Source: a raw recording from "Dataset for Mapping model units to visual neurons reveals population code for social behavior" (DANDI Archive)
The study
The authors ask how lobula columnar (LC) neuron types, which carry visual signals from the optic lobe to the central brain, encode the sight of a female and guide the courtship of male Drosophila. They combine courtship with LC types silenced, a neural-network model and calcium imaging.

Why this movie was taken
It is one of many recordings of LC responses to visual stimuli, covering five types (LC6, LC11, LC12, LC15, LC17); the file does not name its type. A head-fixed 4-7-day-old male on an air-supported ball faced a screen on his right showing moving spots and an animated female; which stimulus played when is not recorded. The tissue is a right-hemisphere optic glomerulus, the massed axon terminals of one LC type, with GCaMP6f (brighter when calcium rises). Single-plane two-photon imaging. Left: fluorescence, fixed contrast. Right: smoothed rise above each pixel's 25th percentile in this clip. The excerpt, from mid-session, lasts 59.7 s: 200 frames, about 0.3 s apart, each averaging 15 raw frames. Sideways motion was corrected (up to 4 raw pixels); depth motion and bleaching were not. Speckle is photon noise. Scale unknown; the picture may be rotated or mirrored.

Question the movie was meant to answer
Does calcium in these axon terminals change during the visual session, and if so when and where?

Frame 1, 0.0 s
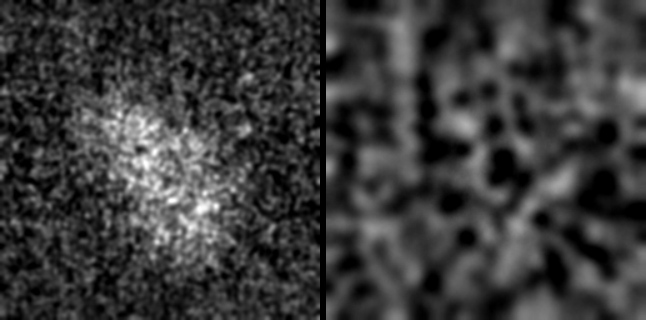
The axon terminals of one LC neuron type are bundled here into a single optic glomerulus, which stands out by its GCaMP6f fluorescence as an elongated, diffuse body against a nearly dark surround. Each LC cell spreads dendrites over a small patch of the lobula, so it samples a small part of the visual field, and sends its axon to this glomerulus. In other work, much of the lobula's retinotopic map is lost in most glomeruli, and central-brain neurons read out the pooled terminals. When a preferred feature crosses a cell's receptive field, depolarization opens voltage-gated calcium channels in its terminals; calcium drives transmitter release and brightens GCaMP6f, which then decays over roughly a second. The session asks whether moving spots or an animated female recruit these terminals, and whether they respond together or in parts.

At this moment the terminals appear to be near baseline. The glomerulus is visible through its resting fluorescence, and its brighter grains may be clustered boutons or simply photon noise. The rise map has weak patches as strong outside the glomerulus as within it, so no calcium response can be distinguished. That fits either no stimulus or one this type ignores; a weak response could also be hidden.

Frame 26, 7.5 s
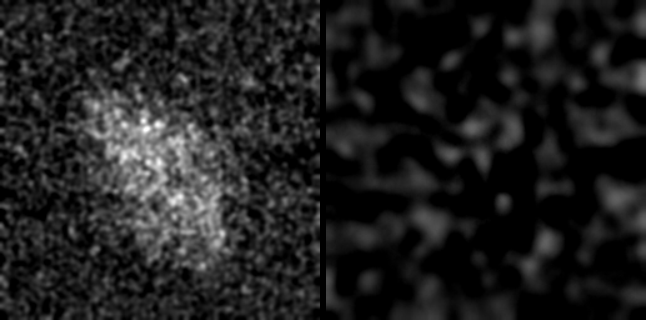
The terminals stay near resting calcium through these 7.5 s, with no response that can be told from noise. The glomerulus keeps its outline and roughly its brightness. Its grains mostly change from one sampled frame to the next, as photon noise does, but averaged over the interval a fixed pattern of bright grains remains. Both readings offered earlier therefore hold: clustered boutons with more indicator or higher resting calcium probably lie beneath the flicker. Around 5.1 s a few patches in the upper half of the glomerulus rise slightly above the rest, but they are barely stronger than patches outside it and do not persist in the same places, so they do not count as local recruitment of terminals.

The rise map also lifts and falls across the whole field, including tissue without labelled terminals, being higher at 0 and 6.3 s and lower at 1.2 and 7.5 s. Calcium in one LC type cannot do that; a shift in background light or detector offset probably can. The cells are either unstimulated, seeing something they ignore, or responding too weakly to detect.

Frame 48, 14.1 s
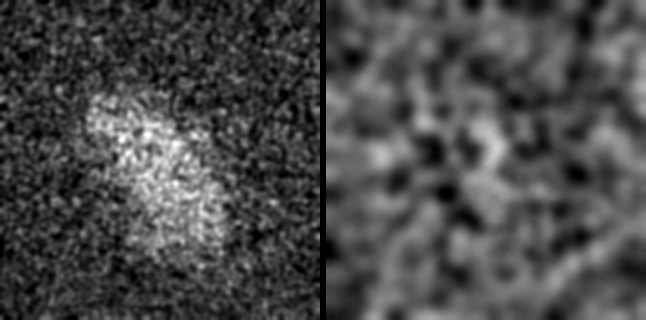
The terminals show two brief calcium rises, at 8.7 and 12.9 s, the first changes in this movie that follow the glomerulus rather than the whole field. Measured above the surround, the whole glomerulus brightens by about 14% at 8.7 s, then falls through 10 and 7% to rest by 9.6 s; at 12.9 s it reaches about 16%, is at 7% by 13.2 s and at rest by 13.5 s. A smaller rise of about 9% comes between them, at 10.5 s. A sudden onset with a decay of some tenths of a second suits GCaMP6f, so many LC axons were probably depolarized together for a moment, by a passing feature or by spontaneous input. The patches are strongest near the middle and, at 12.9 s, also toward the lower end, but all parts of the glomerulus take part.

The surround is unusually steady here, and photon noise averages out over so large an area, so neither explains the rises. A small depth shift could still brighten only labelled tissue, though the glomerulus does not move sideways.

By 14.1 s the rise map lifts everywhere, including unlabelled tissue, which again points to background light or detector offset. By then the second rise is already over.

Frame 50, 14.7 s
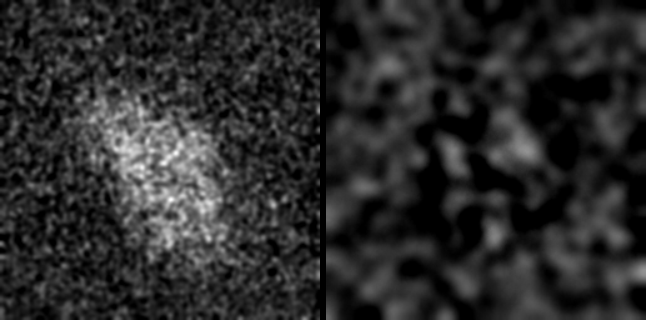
The terminals are back near resting calcium, and these 0.6 s show no coordinated response. The lift across the whole field mostly ends within about 0.3 s and goes from unlabelled tissue too, so its loss is a change in background light or detector offset, not calcium leaving the terminals. With it gone, much of the glomerulus lies at or below its 25th-percentile level. No trace of the rise at 12.9 s is left, as expected of GCaMP6f nearly two seconds later.

One patch in the upper half of the glomerulus brightens at 14.4 s, leaving only a smaller, fainter remnant nearby at 14.7 s, when other patches appear elsewhere. A few neighbouring terminals could have fired briefly, but dark patches lie among the bright ones, as expected where photon noise is larger over brighter resting fluorescence. Noise remains the likelier explanation for this patch. It says little about the two earlier rises, which involved the whole glomerulus rather than one spot.

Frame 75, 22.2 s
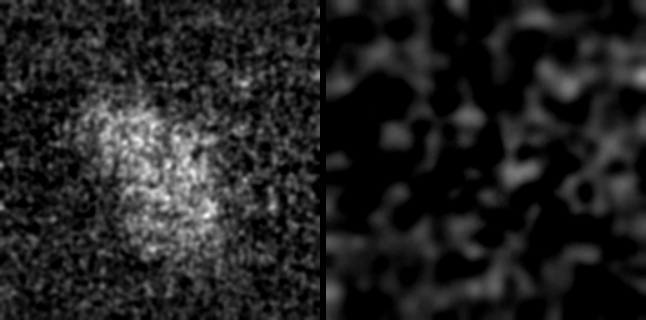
The terminals stay near resting calcium for another 7.5 s, with no response that outlasts the flicker. The nearest candidate, at 15.9 s, is a patchy rise at the upper end of the glomerulus with a small spot near its middle while most of the surround is darker. A few neighbouring terminals could have fired, but the patch is largely gone by 17.1 s, and a smaller patch in the lower half at 21.0 s does not persist either, so photon noise explains both equally well. The stronger lift at 18.6 s includes unlabelled tissue, so it is again a background change, and by 22.2 s most of the glomerulus is at or below its 25th-percentile level.

A bright grain near the lower edge recurs in about the same place from 17.1 s onward without a matching sustained rise, and it stands out when the interval is averaged. It is probably one of the bouton clusters with high resting fluorescence rather than a group of active terminals.

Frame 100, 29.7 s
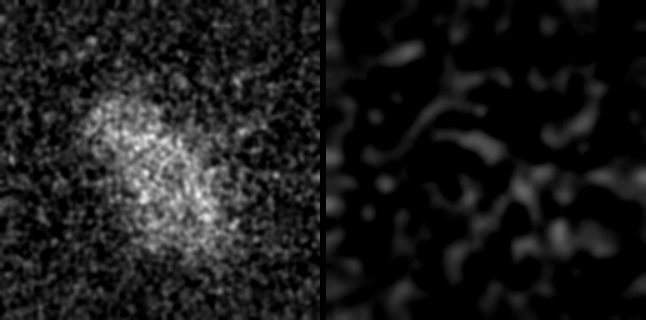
The terminals remain near resting calcium, and no response lasts from one sampled moment to the next. The best candidate for local activity is at 24.6 s, when a few patches rise across the middle of the glomerulus, reaching its lower half, above a dimmer surround. A few neighbouring LC terminals could have fired together, but the glomerulus as a whole does not brighten and only weak traces remain by 25.8 s, so photon noise is the likelier reading. At 27.3 s patches rise in the lower end, about 7% above rest, with little lift in unlabelled tissue; the rise is single and no larger than chance changes elsewhere. The lift at 23.4 s is more even and includes unlabelled tissue, so it is background.

By 29.7 s the remaining weak patches run across the glomerulus border without following it. The bright grain near the lower edge is not distinct in every sample but remains in the average of the interval, as a resting bouton cluster should. Whatever the male is being shown, this LC type is not strongly or lastingly recruited in this plane.

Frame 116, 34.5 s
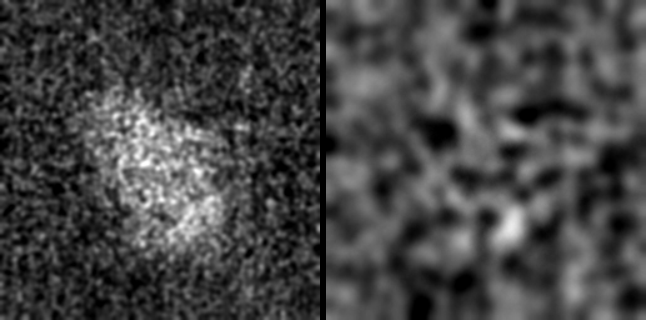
The terminals stay near resting calcium until about 33.0 s, then show one candidate for local activity at 34.5 s. A compact patch near the lower end of the glomerulus rises well above its surroundings, and the matching terminals look bright in the fluorescence too. A few neighbouring LC axons may have been depolarized, admitting calcium while the rest stayed quiet. This is only a guess: the patch was not distinct at 33.6 s, when a smaller one lay nearby and another about as strong lay outside the glomerulus. Photon noise over bright resting terminals, or a small depth shift, could also produce it. If calcium did rise, GCaMP6f should keep the patch visible in the next few frames.

The broader lift at 33.6 and 34.5 s spans unlabelled tissue, so background light or detector offset, not recruitment of the whole LC population, is the likely cause. An earlier patch near the glomerulus edge, at 30.6 s, had mostly faded by 31.2 s and remains indistinguishable from noise.

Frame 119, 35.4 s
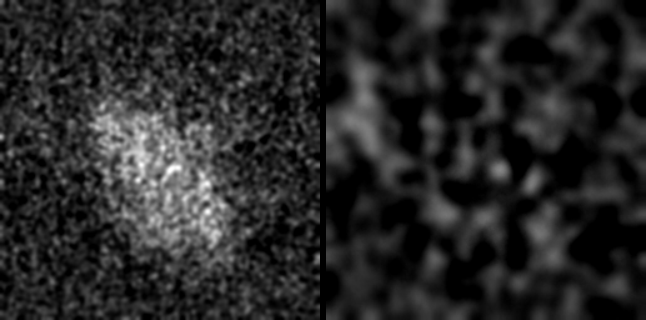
The terminals show no response that carries through these 0.9 s, and the candidate near the lower end of the glomerulus now looks much weaker. If calcium had risen there at 34.5 s, GCaMP6f should have kept those terminals visibly bright in the next frame or two. Instead the compact patch is reduced to weak traces by 34.8 s, so photon noise or a momentary depth shift is the better explanation, although a very small, brief transient cannot be excluded.

A patch near the middle of the glomerulus rises at 35.1 s, and a smaller one lies beside it at 35.4 s, where the fluorescence also has a few bright grains. Neighbouring LC terminals could have fired in turn, but the two patches barely overlap and are no stronger than earlier flicker.

The general lift drains away from labelled and unlabelled tissue alike, as expected of background light or detector offset rather than calcium clearance.

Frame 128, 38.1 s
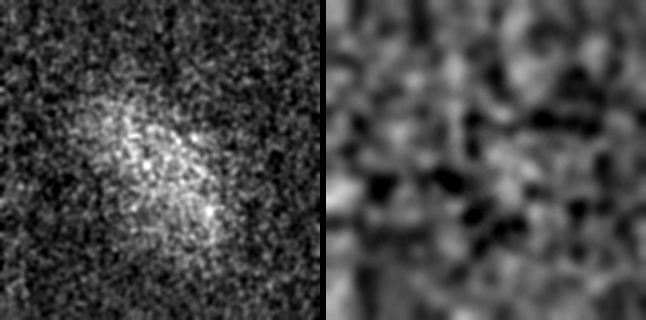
The LC terminals stay near resting calcium, with one brief candidate for local activity. At 36.0 s a compact patch rises at the upper end of the glomerulus, over terminals that also look bright in the fluorescence, while most other tissue lies at or below its 25th-percentile level. A few neighbouring axons could have fired, but at 36.3 s only a weaker patch remains, displaced toward the glomerulus edge, and by 36.6 s neither is distinct. GCaMP6f should fade more slowly and in place, so photon noise is likelier. The patches from 35.1 and 35.4 s are also gone by 36.0 s, which weakens the idea of terminals firing in turn.

The strong rise at 38.1 s is as marked in unlabelled tissue as in the glomerulus, so background light or detector offset explains it, and it could mask a weak response. The grain near the lower edge recurs from 37.2 s with little matching rise, modestly supporting a resting bouton cluster.

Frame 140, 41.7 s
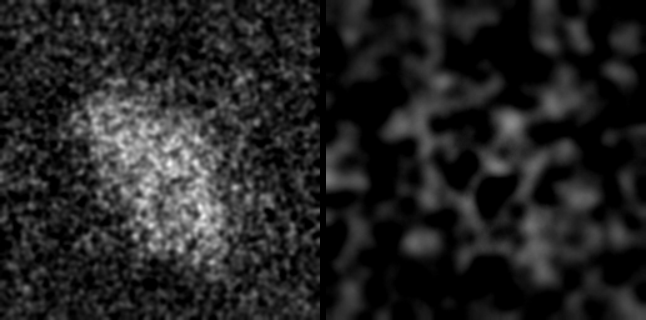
The LC terminals show a run of weak calcium rises from 39.3 to 41.4 s. Measured above the surround, the glomerulus stands about 10% over rest at 39.3 s and 5% at 39.6 s, is back at rest at 39.9 s, and rises again to 8% at 40.2 s and 11% at 41.1 s before returning to rest at 41.7 s. Over the whole run it averages about 6% above rest, more than in any earlier stretch of this length since 14.4 s. The upper half and middle carry nearly all of it, while the lower end hardly changes. Several groups of LC axons may have been depolarized in quick succession, by repeated features or by spontaneous input. Any one of these rises is close to the scatter between frames, and depth movement was not corrected, so the run is better evidence than its parts.

The patches themselves change place, from the middle and upper half at 39.3 s to one flank near the middle by 40.5 and 41.1 s. Photon noise over a weak shared rise would look the same, so this does not show separate groups of terminals.

The lift at 38.1 s has gone from labelled and unlabelled tissue alike by 38.7 s, confirming a background change. The lower-edge grain is fainter here than before.

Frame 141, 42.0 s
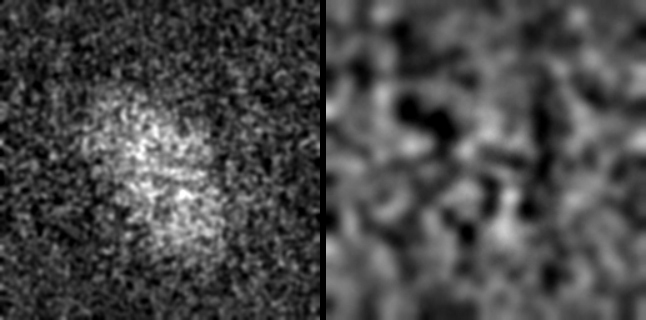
The LC terminals show no calcium response that can be told from background at 42.0 s. Unlabelled tissue rises within 0.3 s as much as most of the glomerulus, so background light or detector offset is the likely cause, as in the earlier lifts, not recruitment of the whole LC population.

Within that lift, a patch in the lower half of the glomerulus is among the strongest, near terminals that also look bright in the fluorescence. A few neighbouring axons could have been depolarized, but patches nearly as strong lie outside the labelled tissue, and this one was only faintly suggested at 41.7 s. Part of the upper end stays at or below its 25th-percentile level despite the lift, and faint streaks cross the middle of the glomerulus. Noise, or slight brain movement during the scan, could explain this unevenness without any calcium change. A real transient should leave the lower patch visible over the next few frames.

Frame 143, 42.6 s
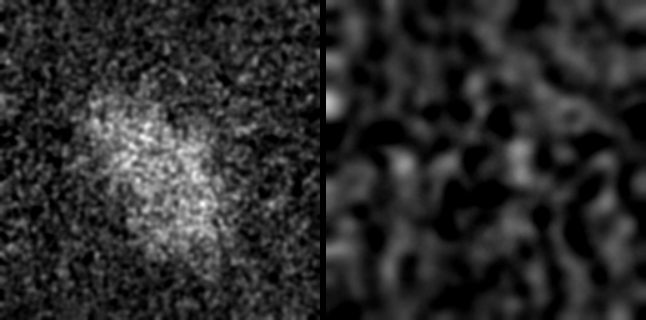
The LC terminals show no response that carries through these 0.6 s, and the lower-half candidate from 42.0 s fails its test. GCaMP6f should have held a real calcium rise there for several frames, but at 42.3 s those terminals lie mostly at or below their 25th-percentile level. Only a faint patch is nearby at 42.6 s, so noise or slight brain movement is the better explanation for the candidate.

Along one flank near the middle of the glomerulus, a patch rises at 42.3 s and another lies close by at 42.6 s, over fairly bright terminals. A few neighbouring axons could have fired, but the patch changes place and shape, and a similar one lies just beyond the opposite edge, with a stronger one farther out in unlabelled tissue.

The general lift drains over both frames from labelled and unlabelled tissue alike, which again suits background light or detector offset rather than calcium clearance.

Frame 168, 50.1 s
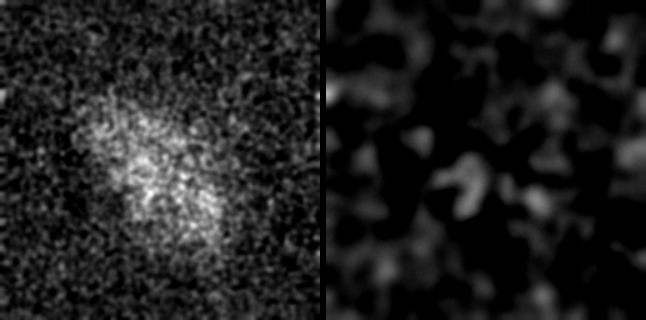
The LC terminals keep their resting GCaMP6f signal while the background beneath it collapses. Unlabelled tissue dims from 45.9 s, is nearly black by 46.8 s and is back at 48.0 s, within a single frame, yet the glomerulus remains outlined throughout. The rise map empties because every region lies below its 25th-percentile level, so this is not calcium leaving the terminals. The glomerulus also becomes less noisy as it dims, which suits a real loss of stray light better than a detector offset. If the light leaks from the stimulus screen, a scene that darkens over two seconds and then resets, such as a growing dark object, would fit, but that is a guess. In recordings from two other males in this dataset a similar two-second dip coincides with a strong rise in the glomerulus. Here no response is resolved, though the background falls too low to be measured, so a modest one could be missed.

When the background has returned, patches rise in the middle and lower half of the glomerulus at 48.9 s but also outside it. At 50.1 s a compact patch near the middle partly overlaps one of them, over bright terminals, but its shape and position differ, so noise remains as likely as activity of a few LC axons.

Small spots beyond the upper flank, clearest at 47.7 s, stay in place, so they are real structures, either labelled neurites or autofluorescence.

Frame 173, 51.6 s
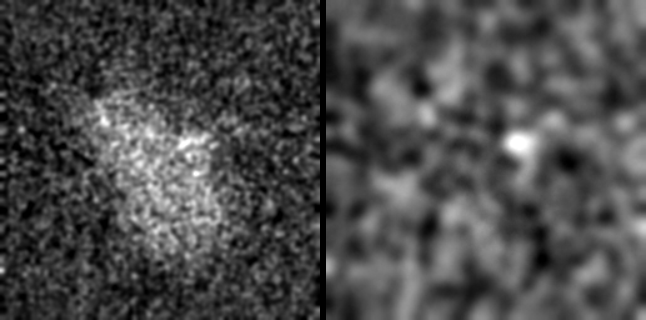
The LC terminals give their sharpest local candidate so far at 51.6 s, on one flank of the upper half of the glomerulus, while the rest show no coordinated response. A compact patch rises well above even the lifted surround, and the terminals beneath it form a short bright streak in the fluorescence. A few neighbouring axons may have been depolarized, admitting calcium. Weaker patches lay close by at 50.4 and 51.3 s, but little stood there at 50.7 s, so they do not form a continuous rise. The flank's outline also looks altered, so slight brain movement carrying brighter terminals into place is a strong alternative. Real calcium should keep this site bright in the next few frames.

The candidate from 50.1 s fails that test, leaving only displaced traces at 50.4 s. Compact patches on the opposite flank at 50.7 and 51.3 s nearly coincide but vanish between, too fast for GCaMP6f. The general lifts at 50.7 and 51.6 s include unlabelled tissue, so they are background.

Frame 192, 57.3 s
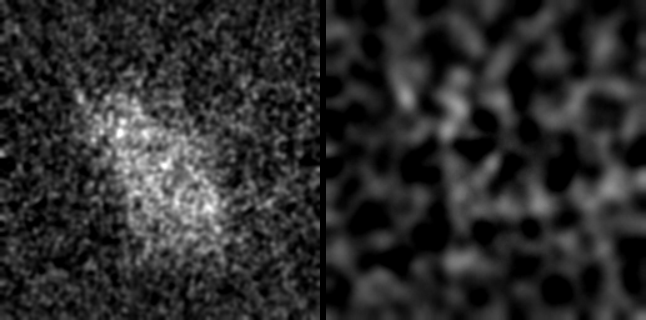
The LC terminals give the largest coordinated calcium rise so far, just after 51.6 s. Measured above the surround, the whole glomerulus stands about 12% over rest at 51.9 s, peaks near 18% at 52.2 s, then falls through 10, 7 and 5% to rest by 53.4 s. It is strongest in the upper half and weakest at the lower end. A rise within 0.6 s and a decay over about a second are what GCaMP6f should give if many LC axons were depolarized together and admitted calcium. A depth shift cannot be ruled out, but the glomerulus does not move sideways and the small spots beside it do not brighten. A smaller rise of about 8% follows at 53.7 s.

Background also steps up in unlabelled tissue at 51.6 s and stays mostly high until 55.8 s. If this light leaks from the stimulus screen, a new scene may have triggered the terminals about 0.3 s later, but the stimulus is not recorded.

Within the rise, bright patches wander from frame to frame, as photon noise over a shared response would make them. The 51.6 s flank site does not stay bright, leaving only a weaker patch just inside it at 52.5 s. A streak along the same flank at 55.5 s is local and brief, so noise or slight brain movement can explain it. By 56.4 s, and still at 57.3 s, the rise map dims across labelled and unlabelled tissue alike, a background change.

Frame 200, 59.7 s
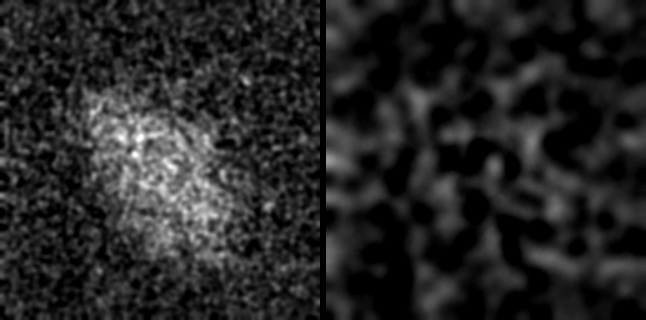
The LC terminals end the clip at rest, after another weak coordinated rise. Measured above the surround, the whole glomerulus stands about 9% over rest at 57.6 and 58.2 s, with 3% between and after, and is back at rest by 59.1 s. By 58.2 s most of the surround has darkened while the glomerulus stays raised, with patches across its middle. A group of axons was probably depolarized twice in quick succession, weakly. The patches change shape each time, which noise over a shared rise would produce, so they do not map which terminals were active. A small depth shift remains possible.

The lift at 58.8 s spans unlabelled tissue and is gone by 59.4 s, so it is background. A bright spot in the upper half at 59.4 s does not persist.

Across the minute, this LC type shows several brief, weak rises shared by much of the glomerulus, the largest at 52.2 s, but no strong or lasting recruitment. Weakly effective stimuli or spontaneous input could explain them; steady calcium elevation would be hidden in the percentile baseline.

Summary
Each LC neuron samples a small patch of the visual field through its lobula dendrites and sends its axon to a shared glomerulus. There, depolarization admits calcium, which drives transmitter release and brightens GCaMP6f. In this movie the terminals of one LC type kept a visible resting signal and much the same outline from 0.0 to 59.7 s, and added several brief, weak rises shared by much of the glomerulus. Measured above the surround, these reached about 14% over rest at 8.7 s, 9% at 10.5 s, 16% at 12.9 s, 18% at 52.2 s and 9% at 57.6 and 58.2 s, with a run averaging 6% from 39.3 to 41.4 s. The clearest began within 0.3-0.6 s and decayed over about 0.6-1.2 s, as GCaMP6f should, and together they were stronger toward the upper end of the glomerulus than the lower. From 14.4 to 38.1 s the terminals stayed at rest. Compact local patches, as at 34.5 and 51.6 s, did not persist and were no commoner than in unlabelled tissue of equal area. Larger changes, such as the lifts at 14.1, 38.1 and 42.0 s and the drop from 45.9 to 47.7 s, included unlabelled tissue, so they came from background light or detector offset, not LC calcium.

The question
Calcium probably does change, briefly and weakly, and across most of the glomerulus rather than at one site. The rises at 8.7, 12.9 and 52.2 s are well supported: separate parts of the glomerulus agree, photon noise averages out over that area, and the surround does not follow the same course. Those at 10.5, 39.3-41.4 and 57.6-58.2 s are less certain. Depth movement was not corrected and could contribute, although the spots outside the glomerulus do not brighten with the rises. The movie cannot say what caused them, because stimulus times and LC type are unknown. The rise at 51.9-52.8 s follows a step up in background at 51.6 s, which may be screen light and thus a new scene. Elevation lasting most of the clip would be hidden in the percentile baseline.

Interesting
1. The background sinks over about two seconds from 45.9 s and returns within one frame by 48.0 s. Recordings from two other males show a similar dip together with strong glomerular rises, so it may be a darkening, perhaps expanding, stimulus that this LC type answers little or not at all. Confidence is moderate that it is stray light, low for the stimulus. Stimulus logs or a photodiode on the screen would settle it.

2. Resting terminals have a stable pattern of bright grains under the flicker, including one near the lower edge and brighter ones near the middle and in the upper half. They are probably bouton clusters with dense indicator or high resting calcium. That they are fixed is nearly certain, their identity less so; a calcium-insensitive red marker would test it.

3. Several small spots beyond the glomerulus also keep their places all through, clearest at 47.7 s when the background is dark. They could be labelled neurites, perhaps LC axons outside the main bundle, or autofluorescence. A high-resolution stack and an unlabelled control fly would identify them.

